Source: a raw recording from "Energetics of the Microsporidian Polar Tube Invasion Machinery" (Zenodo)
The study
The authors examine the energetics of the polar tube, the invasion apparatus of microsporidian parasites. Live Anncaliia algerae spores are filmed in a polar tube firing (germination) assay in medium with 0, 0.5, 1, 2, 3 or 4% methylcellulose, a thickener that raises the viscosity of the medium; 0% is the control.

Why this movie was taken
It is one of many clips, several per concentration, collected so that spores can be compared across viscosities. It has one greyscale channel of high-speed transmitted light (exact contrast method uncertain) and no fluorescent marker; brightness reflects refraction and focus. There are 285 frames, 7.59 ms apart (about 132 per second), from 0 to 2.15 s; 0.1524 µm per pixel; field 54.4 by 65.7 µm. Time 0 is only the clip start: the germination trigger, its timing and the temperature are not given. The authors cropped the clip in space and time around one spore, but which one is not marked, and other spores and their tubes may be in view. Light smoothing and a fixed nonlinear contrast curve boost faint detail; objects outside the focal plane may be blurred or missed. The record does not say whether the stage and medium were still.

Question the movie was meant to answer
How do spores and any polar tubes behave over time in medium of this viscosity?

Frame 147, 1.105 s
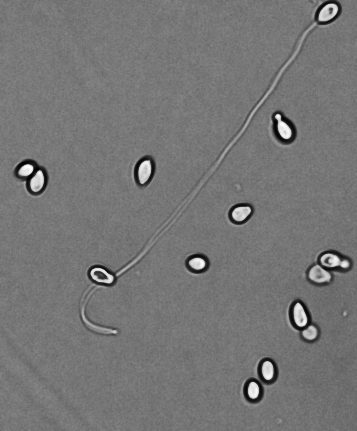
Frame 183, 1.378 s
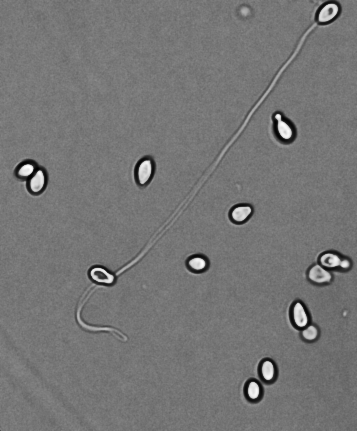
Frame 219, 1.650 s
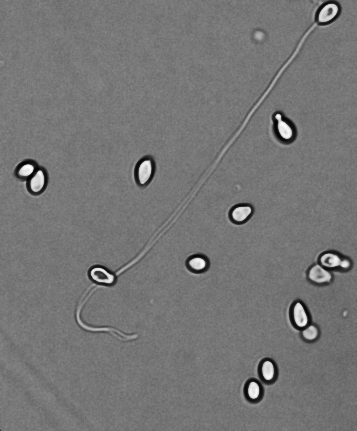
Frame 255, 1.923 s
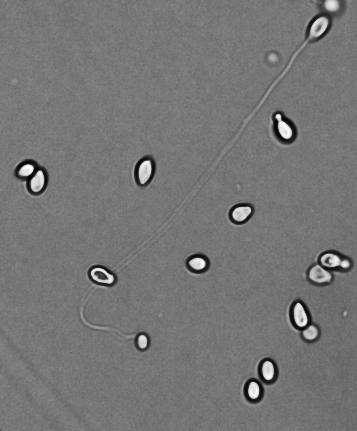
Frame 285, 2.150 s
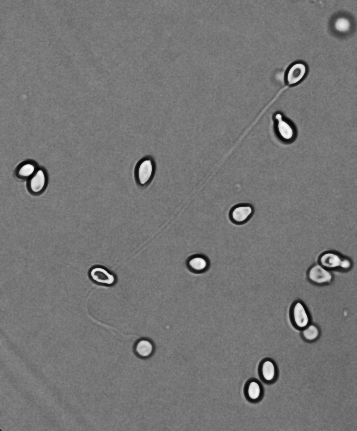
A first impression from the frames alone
The shaft becomes wavy while the recoiling spore pauses, then straightens as the spore moves again. Seen: the spore jumps about 3.6 µm between 1.923 and 1.961 s (near 90 µm/s), moves only about 1 µm by 2.021 s while the proximal shaft shows clear bends, then advances near 30 µm/s as the shaft straightens. Inference: inertia is negligible at this scale, so a spore simply towed by a taut tube should not coast and leave slack. The waviness suggests that the first jump had another contribution, such as a local push or contraction near the spore, that the spore briefly re-adhered, or that the emptied tube has an intrinsic wavy shape that tension later pulls out. The sequence is not explained by one smooth elastic recoil.

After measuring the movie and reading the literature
Recoiling spore briefly pushed backward as tube buckles
In one of three filmed recoils, an empty parasite spore being reeled in along its own shrinking tube was pushed about half a micrometre backward as the tube abruptly bent into waves, before the reeling resumed.

The cause of the backward push cannot be tested in these films, and the push itself was seen in only 1 of 3 recoils.

After an Anncaliia algerae spore expels its contents, its empty tube shortens. Here the shaft is drawn nearly straight, the spore breaks loose near frame 251-252 and is reeled in at about 80 um/s, and shallow bends return. Two other clips show the same order, so waves on release occur in 3 of 3 recoils. The first jump needs no local push; release of stored tension accounts for it. Tension and a naturally wavy shaft are inferred.

The marked interval holds something further. Recoil slows to about 9 um/s by frame 266. Within one frame the shaft 9-19 um from the spore bends sharply: rms 0.085 to 0.209 um, excess contour 0.063 to 0.189 um. The first reader saw a pause; it is a reversal, at 32, 21 and 12 um/s over three frames, about 0.49 um. A second tracker agrees, and static spores measured alike scatter by about 1 um/s.

A slack or re-adhered spore does not predict this, because contour and chord in a fixed window both lengthen. The distal hook also appears to step outward, in two usable row bands of three. The image is a two-dimensional projection: a bend rotating into the plane could exaggerate the contour gain, though not move the spore backward. Per-frame tracking used no time averaging; averaging was used only for the difference image and the shaft near the snag.

The other recoils narrow the claim. In 1% spore 8 the spore slows to 23 um/s while the shaft is wavy, then bursts to 91 um/s as it straightens, without reversing. The 0.5% spore decays smoothly. So stall-with-waves is 2 of 3, and stepwise recoil may be ordinary.

The leading account of the push is a brief thrust from inside the tube, perhaps a last fluid surge, at about 30%. Against it, droplet radius and spore outline show no step. Small shifts of a near bead, a larger bead and the droplet keep a local current possible, and slip at the hidden crossing with the empty spore is the main rival.

The nearest paper opened reports a wavy A. algerae tube and 3% shortening, not breakaway or reversal. The source passages read do not report it. The 1992 study most likely to mention it was not accessible. A tube-coat label, faster frames and more free spores would decide.

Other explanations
Stick-slip or elastic release at the point where the tube crosses the empty spore (about 25%): for, stall and second burst in 1% spore 8, and the crossing is hidden. Against, averaged shaft position near the snag did not shift within 0.25 px, and slip alone should feed one side, not push both ends outward; axial sliding would be invisible.
Passing local flow (about 15%): for, near bead, large bead and droplet all shift slightly at 267-269, and the medium drifts about 14 um/s. Against, far tracers steady, and spore and hook move in opposite directions.
Intrinsic waviness alone (about 10% for frame 267; favoured for the smaller waves at release): against, coiling should draw the ends together.
Out-of-plane bend turning into the image plane (about 10%): could fake excess contour; does not by itself move the spore backward.
Re-adhesion of the spore (about 5%): against, it moved backward, and a pinned spore on a shortening tube gives a straighter shaft.
Contact with the nearby bead (about 5%): bead depth unknown; would not move the hook.
A local push causing the first jump: unnecessary, since breakaway from a taut tube repeats in 3 of 3.

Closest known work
Nearest: PMC7526891 (passages opened). Same: A. algerae tube is wavy as it emerges, the wave shrinks as cargo emerges, and the tube shortens after ejection (E. hellem 24%, A. algerae 3% at 3 s). Differs: no spore breakaway, stall or reversal; here the spore-to-snag arc falls 48.4 to 39.0 um (about 19%), with sliding past the snag not excluded. Left as new: the return of waves at breakaway (3 of 3) and one backward push (1 of 3).
PMC10931468 (passages opened): V. necatrix tube shortens after cargo emergence, wall proposed to stretch and contract; no reversal or tube buckling.
PMC10942582 (passages opened): source paper, as above.
PMC10381864 and PMC7040029 (reviews, keyword passages): PTP1 elasticity only.
Frixione et al. 1992, cited for discharge dynamics, was not available, so an earlier description cannot be excluded.

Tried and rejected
Global drift, refocus, duplicate frames: rejected. Far-field jolt: not seen. Spore-wall collapse: area about 500-513 px with no step. Droplet radius step: none. Failed or discarded measurements: hook y estimator stuck at its limit; one of three disjoint hook bands too noisy; first distal test crashed, rerun; threshold tracking of the two other recoils locked onto static objects, replaced by template tracking; spore centroid at frames 252-256 contaminated by a bead. Some a check static boxes covered their spores only partly, so the static-spore control rests on checks.

